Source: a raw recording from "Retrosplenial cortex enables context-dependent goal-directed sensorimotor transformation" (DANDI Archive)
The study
Thirsty head-fixed mice learn to lick for water within 1 s of a brief deflection of one whisker, but only while one of two background noises plays; the noises alternate every 20 trials. Licking after a tone is always rewarded. The authors ask how context changes the flow of cortical activity from sensation to movement.

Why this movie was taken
It is one of many sessions, here a control in awake mouse PB197. The left dorsal cortex is imaged through the skull; single cells are not resolved. The marker is tdTomato (line inferred; the file says jRGECO1a), so changes reflect blood, movement or stray light, not calcium. One dF/F panel, black -1.5% to white +4.6%, relative to each pixel's 25th percentile in the clip. Anterior right, lateral up, midline along the bottom; the top right corner is outside the brain and can flicker. The clip runs 0 to 29.85 s, 200 frames 0.15 s apart, each averaging 15 raw frames, smoothed and enlarged 2x; stated pixel size 27.8 µm. No haemodynamic, motion or bleaching correction. Events: 2.9 s whisker deflection in brown noise (unrewarded), no lick; 14.0 s no-stimulus trial, first lick about 14.2 s, no water; 20.5 s no-stimulus trial in pink noise (whisker rewarded), no lick. Other movements are not listed.

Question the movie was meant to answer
Without a calcium indicator, does brightness change around stimuli, licks or at other times, and if so where and when?

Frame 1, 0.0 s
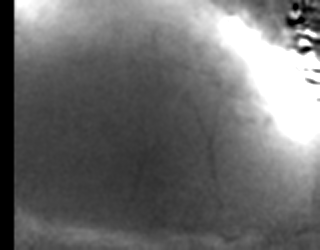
The left dorsal cortex of this awake mouse carries tdTomato (line inferred), whose fluorescence does not follow calcium, so neuronal firing cannot brighten it directly. Haemoglobin in the pial vessels and in the capillaries below absorbs excitation and emitted light. In cortex generally, active neurons and arousal make arterioles dilate within about a second, and the added blood dims fluorescence, while later washout of deoxyhaemoglobin further alters absorption. Licking, whisking or posture changes can also shift the brain under the skull. The control asks how much of this appears around a whisker deflection, a spontaneous lick and quiet trials.

Now, 2.9 s before the deflection, most of the central cortex lies near its own baseline, with a slightly raised strip along the midline, over or near the sagittal sinus. Thin, branching pial vessels are faintly darker than the parenchyma, so their absorption or position differs slightly from baseline. The anterolateral margin exceeds +4.6%, and the posterolateral corner is also high. Such a steep rise, continuous with the flickering non-brain area, more probably reflects stray light or facial or head movement than local blood loss, though one frame cannot separate these. No listed event explains it.

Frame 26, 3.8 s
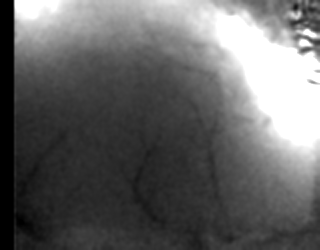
The cortex dims abruptly just after the whisker deflection, probably because haemoglobin absorbs more light or the brain shifts with a small movement. Until 3.0 s central cortex stays slightly bright and its medial pial vessels are nearly merged with the parenchyma. By 3.1 s, about 0.2 s after the deflection, posteromedial cortex has darkened, and by 3.3 s central cortex has lost about 0.75% and the posteromedial corner sits at the bottom of the range. Central cortex then stays low, whereas the corner partly recovers by 3.8 s as branching vessels stand out darker than the tissue.

These vessels run toward the midline, over or near the sagittal sinus, so they are probably veins that have filled, or whose contrast changed when the brain shifted. The dimming is deepest posteromedially and no stronger over whisker S1 than over central cortex. In cortex generally, neurovascular coupling takes about 0.5–1 s to develop, so a fall completed within about 0.4 s fits movement or venous volume better. One trial cannot show that the deflection caused it.

The anterolateral margin stays above +4.6% throughout, so its rise is sustained and not tied to this stimulus.

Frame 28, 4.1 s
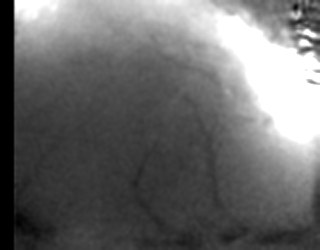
The medial cortex dips a second time, about 0.6 s after its first low at 3.3 s, and recovers within about 0.3 s, so a fast fluctuation rides on the sustained dimming. At 3.9 s the posteromedial corner returns to the bottom of the dF/F range and the branching pial vessels are at their darkest, while central cortex barely changes. By 4.1 s the corner is back near its 3.8 s level, central cortex has risen about 0.3%, and the posterior vessel has nearly merged with the parenchyma. Patches along the anterior midline, over or near the sagittal sinus, stay dark.

Arterioles generally dilate and relax over hundreds of milliseconds to seconds, so this swing is probably not arteriolar. A small brain shift, breathing-related venous volume or incompletely averaged heartbeat fits better, although a slower blood-volume increase may still underlie the sustained dimming. Coming 1.0–1.2 s after the deflection, without calcium-dependent fluorescence, the fluctuation could contaminate a single-trial response, but its link to the stimulus is untested.

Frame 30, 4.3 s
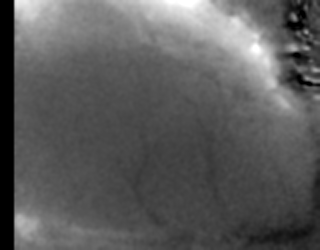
The anterolateral rise collapses within 0.3 s, most probably because the mouse's face, fur or head moved and altered stray light, with little contribution from cortical blood. At 4.1 s a broad band still exceeds +4.6%. It shrinks toward the brain edge by 4.2 s, and by 4.3 s only a narrow rim stays bright while the adjoining non-brain texture rearranges. A drop this steep at the border is too fast and too localised for typical vascular filling. It also corrects my view of the rise as merely sustained: it ends about 1.4 s after the deflection, perhaps as a movement bout ends.

Central cortex brightens only slightly and its pial vessels fade, fitting a small brain shift or falling blood volume. The posteromedial corner, which was still dark at 4.1 s, now turns brighter than its surroundings, while the anterior midline stays dark. These opposite medial changes argue against one uniform vascular response, and with no listed lick, an unlisted movement is likelier.

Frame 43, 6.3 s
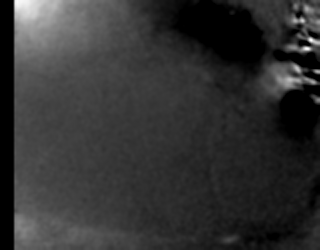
The mouse probably moves its face, fur or a forepaw again, changing the light at the front of the head, because the anterolateral margin reverses from excess to deficit. The raised band persists to about 5.0 s and shrinks to an anterior patch by 5.7 s. Between 6.0 and 6.3 s, two areas at the lateral and frontal edges fall below -1.5%. Shading or lost stray light explains this abrupt, patchy drop better than vascular filling. The band's persistence and reversal weaken my suggestion that a movement bout ended at 4.3 s.

Central cortex brightens at 4.7 s, dims by 5.0 s and stays low, darkest anteriorly; blood volume, spreading shade or both could contribute. The posteromedial corner is darkest at 4.8 s and bright again by 6.3 s, whereas the pial vessels are clearest at 5.3–5.4 s and nearly gone by 6.3 s. This mismatch suggests more than one source, such as brain shift plus venous volume.

The low central signal falls 2–3.5 s after the deflection, when stimulus-evoked hyperaemia could still be present, so this interval is not a stimulus-free comparison. However, whisker S1 dims less than the anterior cortex next to the shaded margin, which argues against a focal whisker response.

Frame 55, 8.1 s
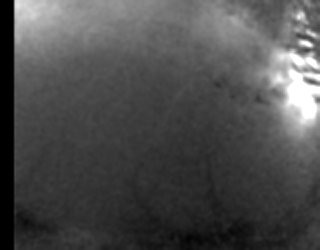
The mouse probably makes another bout of face, fur or forepaw movement, and at its end the medial cortex flashes bright and then dims within 0.15 s. The front-edge deficit spreads along the whole anterolateral margin by 6.9 s, weakens by 7.2 s while some lateral shade remains, and becomes an excess above +4.6% at the frontal edge by 8.1 s. Swings this fast and patchy fit passing shade and stray light.

Central cortex brightens slightly to 7.5 s, and from about 7.1 s a branching pial vessel running toward the midline is brighter than the parenchyma. Fine, relief-like edges in anterior cortex at 7.8 s point to a small brain shift, and the posterolateral corner loses about 3% at the same moment. The posteromedial corner then jumps by about 3% at 7.9 s and falls by about 4.5% by 8.1 s, when that vessel has turned slightly dark, the midline strip is low and the posterolateral corner is bright again.

This fall has nearly the same spatial pattern as the one after the deflection: strongest at the posteromedial corner, the midline strip and the vessels running into it. With no stimulus or lick listed here, and a visible brain shift just before, the recurrence weakens any whisker-specific reading of the dimming from 3.1 to 3.9 s.

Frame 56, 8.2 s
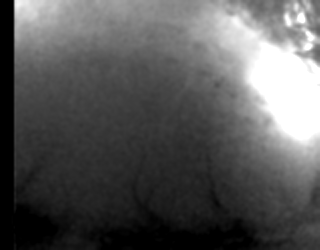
The mouse probably makes a larger, abrupt face, fur or forepaw movement, and cortical blood or brain position changes with it. Within 0.15 s the frontal excess expands into a broad band above +4.6% along the anterolateral margin, with a graded glow reaching the adjoining cortex, while the non-brain texture rearranges. Stray or scattered light fits this far better than a sudden loss of blood.

The medial change has the opposite sign: the posteromedial corner and much of the midline strip fall to or below -1.5%, and pial vessels running toward the midline darken, while central cortex changes little. The vessels show no obvious sideways displacement or bright paired edge, so transient venous filling, perhaps from bracing or straining, becomes more plausible here, although an axial brain shift could do the same. Active arteriolar dilation would probably be slower. This matches or exceeds the medial dimming at 3.9 s with no listed stimulus or lick, further weakening a whisker-specific reading.

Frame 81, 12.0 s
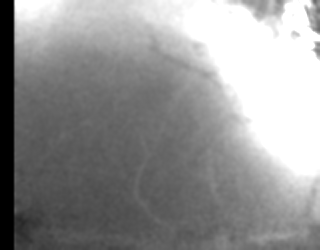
The cortical vessels probably empty in one quick step, then refill and empty again more slowly, because pial branches, midline strip and central cortex swing together. Between 8.4 and 8.6 s the tissue rebounds abruptly: the posteromedial corner gains nearly 4%, central cortex brightens, and the branches running toward the midline become brighter than parenchyma, fitting less absorbing haemoglobin than at baseline. From about 9.0 s these branches and central cortex fade over roughly 1.2 s. By 10.2 s the cortex is dim, with the posteromedial corner near the bottom of the range, and by 11.4 s the bright branches return. The sagittal sinus region's participation favours venous volume, perhaps driven by posture or breathing, although axial brain shift remains possible, especially for the first step.

From 10.2 to 12.0 s the anterolateral excess spreads, probably as another facial or forepaw movement adds stray light. This glow cannot alone explain the bright vessels: they fade by 12.0 s when it is largest, and a lateral vessel is dark beside it. The posteromedial corner also darkens while central cortex stays bright, so the sources separate again. All this precedes the 14.2 s lick without a listed event, so slow brightening could mimic pre-lick activity.

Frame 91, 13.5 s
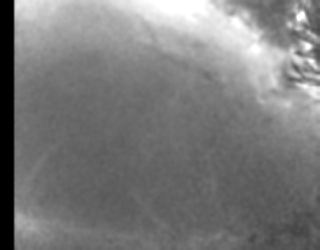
The mouse probably ends a facial or forepaw movement about 0.7 s before its first lick. The anterolateral excess persists until 13.2 s, then collapses within 0.3 s to a lateral remnant, exposing rearranged, probably fur-like texture beyond the brain. Anterior cortex loses its graded glow, but central cortex barely changes, so this stray light contributes little there. As at 4.3 s, the posteromedial corner brightens while the anterior midline darkens. This recurrence fits a postural shift of the head or brain better than cortical processing, and although it could precede licking, one trial cannot link them.

Before that, two time scales run together. The anterior branch toward the midline loses its brightness gradually from 11.4 to 12.4 s and faintly returns by 13.2 s, continuing the slow venous swing. Central cortex dips by about 0.4% at 12.4 s and recovers fully by 12.9 s. The posteromedial corner instead flickers within a few tenths of a second, low at 12.1 and 12.8 s and partly out of step with both. Breathing-related venous volume or brain motion could produce this flicker on top of the slower change.

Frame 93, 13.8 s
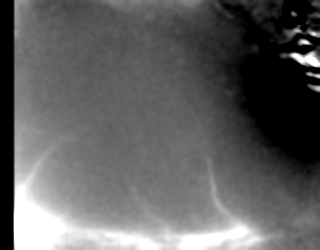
The mouse probably starts a strong face, forepaw or whole-body movement about 0.4 s before its first lick, and blood drains from the medial veins or the brain shifts. Tissue beyond the frontal edge darkens first, at 13.7 s, while the midline is unchanged. By 13.8 s a smooth deficit below -1.5% covers the anterior cortical margin and shades the adjoining tongue/jaw motor area, fitting lost stray light better than blood filling. In the same 0.15 s, the midline strip and posteromedial corner jump to about +4.6% or beyond, and the anterior and posterior vessels converging on them brighten, the middle one much less.

This pattern, roughly the reverse of 8.2 s, follows the sagittal sinus and its likely tributaries, so a sudden fall in venous volume, perhaps from a breath or released straining, is plausible; axial brain movement could mimic it. In running mice, veins draining to the sagittal sinus lose haemoglobin before cortical volume rises (PMC11931294), though in that paper's example map the loss appears only from about 1 s. Arteriolar constriction would be too slow. Central cortex brightens only slightly. Without calcium signals, this change could still pass for pre-lick activity.

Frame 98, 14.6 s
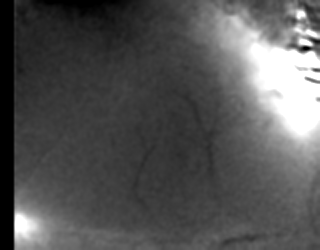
The mouse probably makes one coordinated movement, with bracing or a breath, from before its first lick at about 14.2 s until just after it. From 13.8 to 14.1 s the deficit below -1.5% spreads from the anterior margin along the whole lateral edge, most simply shade from the face or a forepaw, and pulls down the tongue/jaw and anterolateral motor areas. The sagittal sinus strip, posteromedial corner and converging veins stay bright until 14.3 s. By 14.4 s the frontal deficit and the midline strip have largely collapsed in one step, though some lateral shade lasts until about 14.5 s; at 14.6 s the anterolateral margin exceeds +4.6%. The posteromedial corner does not return to baseline: it shrinks to a compact patch that stays well above +3%.

The shared step suggests a common body movement, although head or brain tilt could also produce opposite medial and lateral changes. Elsewhere, licking and chewing are among the strongest drivers of mouse brain movement (PMC12119086). Central cortex dims, and the anterior and middle veins become darker than parenchyma, consistent with venous refilling or brain shift. The largest swing begins before the lick and reverses around it, so in one trial with no stimulus or water, it could imitate lick-related cortical activity.

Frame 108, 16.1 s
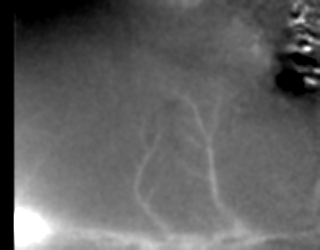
The cortex probably fills with blood and then clears over about 1.5 s, as slowly as the vein swings between 8.6 and 12.4 s. After the lick, central cortex dims further, deepest at 14.8–15.0 s, fitting added blood volume, possibly hyperaemia from movement or arousal. From 15.0–15.1 s the sagittal sinus strip and the anterior trunk turn bright, with the trunk's upstream branches rising together with it and the middle vein about 0.2 s later. By 15.6 s both trunks and their tributaries stand out, and they remain bright at 16.1 s as the parenchyma recovers. Short, dark, vessel-like streaks between the trunks at 14.8–15.3 s could be dilated arteries.

Washout of deoxyhaemoglobin could brighten veins this way. Falling venous volume fits at least as well, because sinus, trunk and branches change almost together; axial brain shift also remains possible. The posteromedial corner stays bright almost throughout, dipping briefly at 14.8 s.

The frontal excess persists to 15.6 s with one brief dip, then collapses into a local deficit by 16.1 s, probably as the face or a forepaw moves. The veins stay bright meanwhile, so the shared ending I emphasised around the lick does not hold generally. This tail could contaminate post-lick signals.

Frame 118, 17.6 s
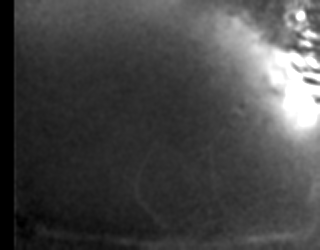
The mouse probably makes another whole-body movement, and its end switches front, midline and veins together within 0.15 s. From 16.4 to 16.8 s a deficit spreads along the anterolateral margin, fitting shade from the face or a forepaw. The sagittal sinus strip and posteromedial corner stay bright to 17.2 s, joined by a posterior branch converging on the corner, while the anterior trunk loses about half its contrast. Central cortex dims gradually from 16.2 s; added blood or spreading shade could contribute.

Between 17.2 and 17.4 s everything flips: the frontal edge rises by more than 3%, the posteromedial corner falls by more than 4%, the midline strip loses about 2%, and central cortex drops by about 0.7%. By 17.6 s the frontal excess exceeds +4.6% and the veins have nearly merged with the parenchyma, the middle one least. This roughly reverses 13.8 s and ends a bright state of the corner that had lasted about 3.5 s. So rapid a loss fits venous refilling or axial brain shift better than oxygenation changing alone, and held posture could explain how long the bright state lasted.

Only the first lick is timed, so later licks cannot be excluded, but this recurrence weakens a lick-specific interpretation.

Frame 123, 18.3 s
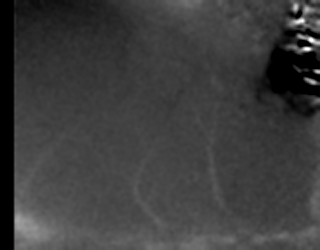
The medial veins probably lose absorbing blood again, or the brain shifts along the optical axis, before the mouse's face or forepaw changes position. By 17.7 s the posteromedial corner has swung from dark to bright and the three veins running toward the midline have sharpened, while the frontal excess is still expanding. The corner peaks at 18.0–18.2 s. The frontal excess starts to collapse only at 18.0 s, becoming a deficit below -1.5% by 18.3 s, most simply from shade, so stray light at the front cannot be driving the veins.

By 18.3 s the corner and posterior vein have both lost about half their excess, while the anterior trunk fades less and stays bright. The posterior vein follows the corner it runs into, so a tilt or local movement there is as likely as separate venous drainage. Central cortex also brightens within about 0.4 s, so the low level reached after the step at 17.4 s was brief and probably did not reflect lasting tissue hyperaemia. No stimulus is listed here, but licks after the first are not timed.

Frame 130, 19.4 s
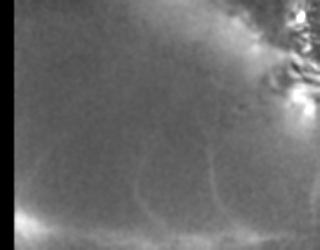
The mouse probably moves its face or a forepaw off the front of the head, and the posterior cortex brightens almost at once, through venous emptying or brain tilt. The frontal deficit persists to 18.9 s, becomes a weak excess at 19.1 s, and by 19.2 s is an excess at the frontal edge with a graded band along the anterolateral margin, fitting shade replaced by stray light.

The posteromedial corner flickers meanwhile: it weakens at 18.6 s, brightens at 18.8 s, drops almost to baseline at 18.9–19.1 s, then rises sharply by 19.4 s. The posterior vein weakens and strengthens with the corner at each step, while the anterior trunk stays visible throughout. The vein's shared flicker points to local movement, tilt or volume change near the corner rather than to drainage of one vein, and a uniform venous change does not fit.

Central cortex changes little until 19.1 s, then brightens broadly by 19.4 s; scattered light may contribute, but the local corner rise needs another source. With no event listed here, this unsteady level complicates the baseline of the 20.5 s trial.

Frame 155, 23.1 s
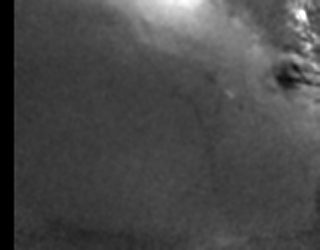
The medial cortex dims in two abrupt steps, probably from brief venous filling or brain tilt during movement, and stays dim after the second. At 19.8 s central cortex loses about 0.5% and the posteromedial corner nearly 3% in 0.15 s. The corner then stays low until 21.0 s, apart from one brief brightening of the whole cortex at about 20.6 s, which is gone 0.15 s later. Lasting recovery comes only at 21.1 s, so the no-stimulus trial at 20.5 s starts on a lowered, unstable posteromedial baseline.

The anterolateral excess is largest at 21.1–21.3 s and mostly collapses by 21.9 s, probably with a strong facial or forepaw movement, while veins and corner stay bright. At 22.5 s the second step arrives as the frontal excess returns: central cortex loses about 0.65% in 0.15 s, and the corner and posterior vein fall below or near -1.5%. By 22.8 s the corner has recovered, but central cortex stays near baseline and the anterior trunk is dark until 23.1 s. The steps are too fast for arteriolar dilation; the remainder could include movement- or arousal-related hyperaemia or a sustained brain shift.

With no whisker deflection or listed lick, this second fall is as fast as the one at 3.1–3.3 s and has the same medial pattern, so a whisker stimulus is not needed to produce it.

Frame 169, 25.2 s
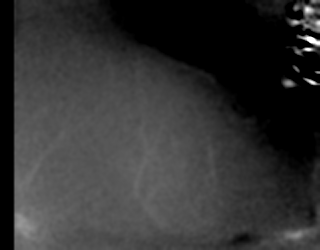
The mouse probably makes another strong face or forepaw movement, and blood leaves the cortex or the brain shifts while it is under way. The frontal excess fades by 23.4 s. At 23.9 s two patches at the front fall below -1.5%, then merge into a deficit along the whole anterolateral margin by 25.2 s, most simply spreading shade.

Central cortex dips at 24.0 s and is dimmest at 24.3 s, both times with a sharp fall of the posteromedial corner, so shade alone does not explain it. It then gains about 1.3% within 0.8 s, peaking at 25.0 s while the deficit is still growing. By 25.2 s all three veins exceed the parenchyma. Shade cannot do this, so less absorbing blood or axial brain movement is needed. So quick a rebound also weakens the hyperaemia I allowed for at 23.1 s.

The posteromedial corner alternates bright and dark, in steps as short as 0.15 s at 24.0–24.3 s, probably from breathing or motion. A dark spot that develops beside bright tissue at the anterior midline from 24.1 s suggests some sideways shift too. No stimulus or lick is listed here.

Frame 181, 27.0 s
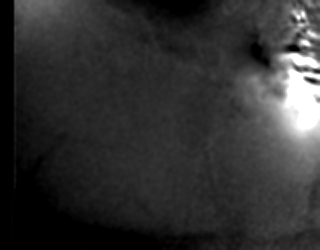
The mouse probably ends one face or forepaw movement and abruptly makes another, and the medial veins then refill or the brain tilts. The anterolateral deficit spreads back along the lateral edge by 25.8–26.1 s, then retreats while fur-like texture beyond the frontal edge rearranges, fitting a moving shadow. The anterior trunk fades by 25.5 s and the other two veins by 25.8 s. Shade may dim the central cortex too, but the veins' lost contrast needs returning blood or brain shift.

Between 26.7 and 27.0 s the frontal edge jumps above +4.6%, while the posteromedial corner and posterior midline fall below -1.5%, the posterior vein turns dark and central cortex dims. Added stray light cannot darken these regions. This repeats the 8.2 s pattern and roughly reverses 13.8 s, so movement probably couples front and midline repeatedly. Venous filling from bracing and tilt remain inseparable. No listed event coincides, so this large medial dimming needs no whisker stimulus.

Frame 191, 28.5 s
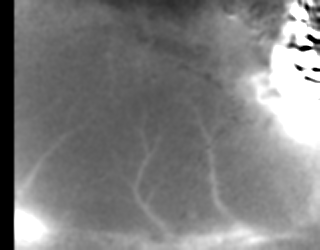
The medial veins probably empty in two stages, anterior first and posterior last, or the brain settles back after the movement near 27.0 s and then moves again. The anterior trunk and nearby sinus strip brighten first, by 27.4–27.5 s, with the middle vein faint by 27.6 s and clear by 28.1 s. The posterior vein turns from dark to bright only by 28.2 s, and the posterior midline stays dark until then. Central cortex brightens gradually alongside, fitting falling blood volume or deoxyhaemoglobin washout. The order differs from 15.0–15.6 s, when posterior corner, trunk and middle vein rose within about 0.4 s, so it is not a fixed drainage sequence; regional drainage or slow tilt could both produce it.

The last step is faster and follows a brief dip at 28.3 s: by 28.5 s the posteromedial corner has jumped by more than 4% and the sagittal sinus strip brightened sharply, too fast for washout alone. The frontal excess expands and texture beyond the brain rearranges from 28.2 s, so a new face or forepaw movement probably contributes. Front and midline are now both bright, so the opposite-sign coupling I proposed at 27.0 s is not fixed. No listed event explains this whole-cortex brightening.

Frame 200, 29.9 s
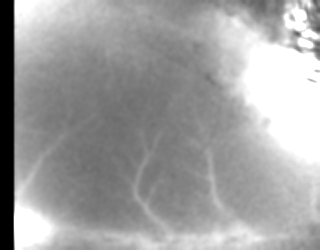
The mouse probably completes its face or forepaw movement by 28.8 s and holds the new posture, while the cortex slowly loses absorbing blood or collects more scattered light. The relief-like edges in anterior cortex vanish by 28.8 s, fitting a brief brain shift, and the fur-like texture then stays nearly still. The anterolateral excess jumps by 28.8 s and spreads more gradually afterward.

Central cortex brightens over about 1 s and the posterolateral corner climbs past +4.6%, while the sagittal sinus strip and posteromedial corner stay high. Fine tributaries of the middle vein emerge, but upstream branches of the anterior trunk fade. Blood washout could cause this; so could added light, which raises dF/F most where baseline fluorescence is low, as in veins and dim edges. I previously underweighted that possibility for bright veins.

The clip thus ends with one of its broadest brightenings and no listed event: without calcium signals, large fluctuations occur with or without stimuli, mainly at the front and midline.

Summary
TdTomato does not follow calcium, so firing cannot brighten this cortex directly. Haemoglobin absorbs the fluorescence, while movement shifts the brain and changes stray light. These probably acted throughout, with no quiet baseline. After the 2.9 s deflection, central cortex lost about 0.75% between 3.0 and 3.3 s, and the medial cortex dipped again at 3.9 s. Medial steps with nearly the same map recurred without a listed event at 8.1, 17.4, 19.8, 22.5 and 26.9 s. Around the 14.2 s lick, the sagittal sinus strip and posteromedial corner jumped at 13.8 s; the strip collapsed by 14.4 s, but the corner stayed bright until 17.2 s. Central cortex was dimmest at 14.8–15.0 s, then medial veins brightened by 15.6 s. The clip ended with its brightest central level at 29.7 s.

The anterolateral margin switched repeatedly between excess and deficit, probably from face, fur or forepaw movement. The vessels running to the sinus are probably veins. Fast medial swings fit venous volume or axial brain shift; slower ones, such as 8.6–12.4 s, could include hyperaemia and washout.

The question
Yes: brightness changes without a calcium indicator, and the movie shows this clearly. It answers only partly whether events cause the changes. Central cortex fell about 1% in 0.9 s after the deflection, but about 1.1% from 25.0 s with no event and 1.5% around the lick. The fall at 22.5 s was as fast as the one at 3.1–3.3 s. In another session of this mouse, two deflections were followed by a small rise and a fall, and similar medial steps occurred away from events. The midline brightens before the lick (13.8 s) and central cortex dims after it, yet the quiet end of the clip is brighter. The 20.5 s trial began on an unstable baseline, with one brief whole-cortex flash. The largest changes lie at the anterolateral margin, posteromedial corner, sinus and veins. The front artefact reaches the tongue/jaw and anterolateral motor areas, which swung by 4–5% and followed the margin, against 2% over whisker S1. One trial of each type cannot establish timing-locked responses, and movement and blood remain unseparated.

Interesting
1. The posteromedial corner and sinus change by 3–4% within 0.15 s (8.6, 13.8, 17.4, 28.5 s), often as the front of the head changes. Bracing or breathing may alter venous volume or push the brain; elsewhere, licking and chewing move the mouse brain strongly (PMC12119086). Confidence is high for the change, low for its cause. Abdominal EMG, breathing records and unaveraged frames with motion tracking would test it.

2. Medial veins brighten with some movements. In running mice, veins draining to the sagittal sinus lose haemoglobin early (PMC11931294), which would brighten them here. The order varied: anterior first, posterior about 0.8 s later near 27–28 s, but nearly together at 15 s. The anterior trunk's brightness did not follow the frontal glow, so stray light from there is unlikely to explain it. Confidence is moderate for the timing, low for drainage over tilt. Two-wavelength reflectance imaging with focus tracking could separate them.

3. The front and midline changed together about 0.4 s before the lick. Preparatory body movement could imitate premotor activity, especially in the shaded lick-related motor areas. Confidence is low from one lick; similar swings occur elsewhere. Many licks aligned to face and body video, with matched movements without licking, would test this.

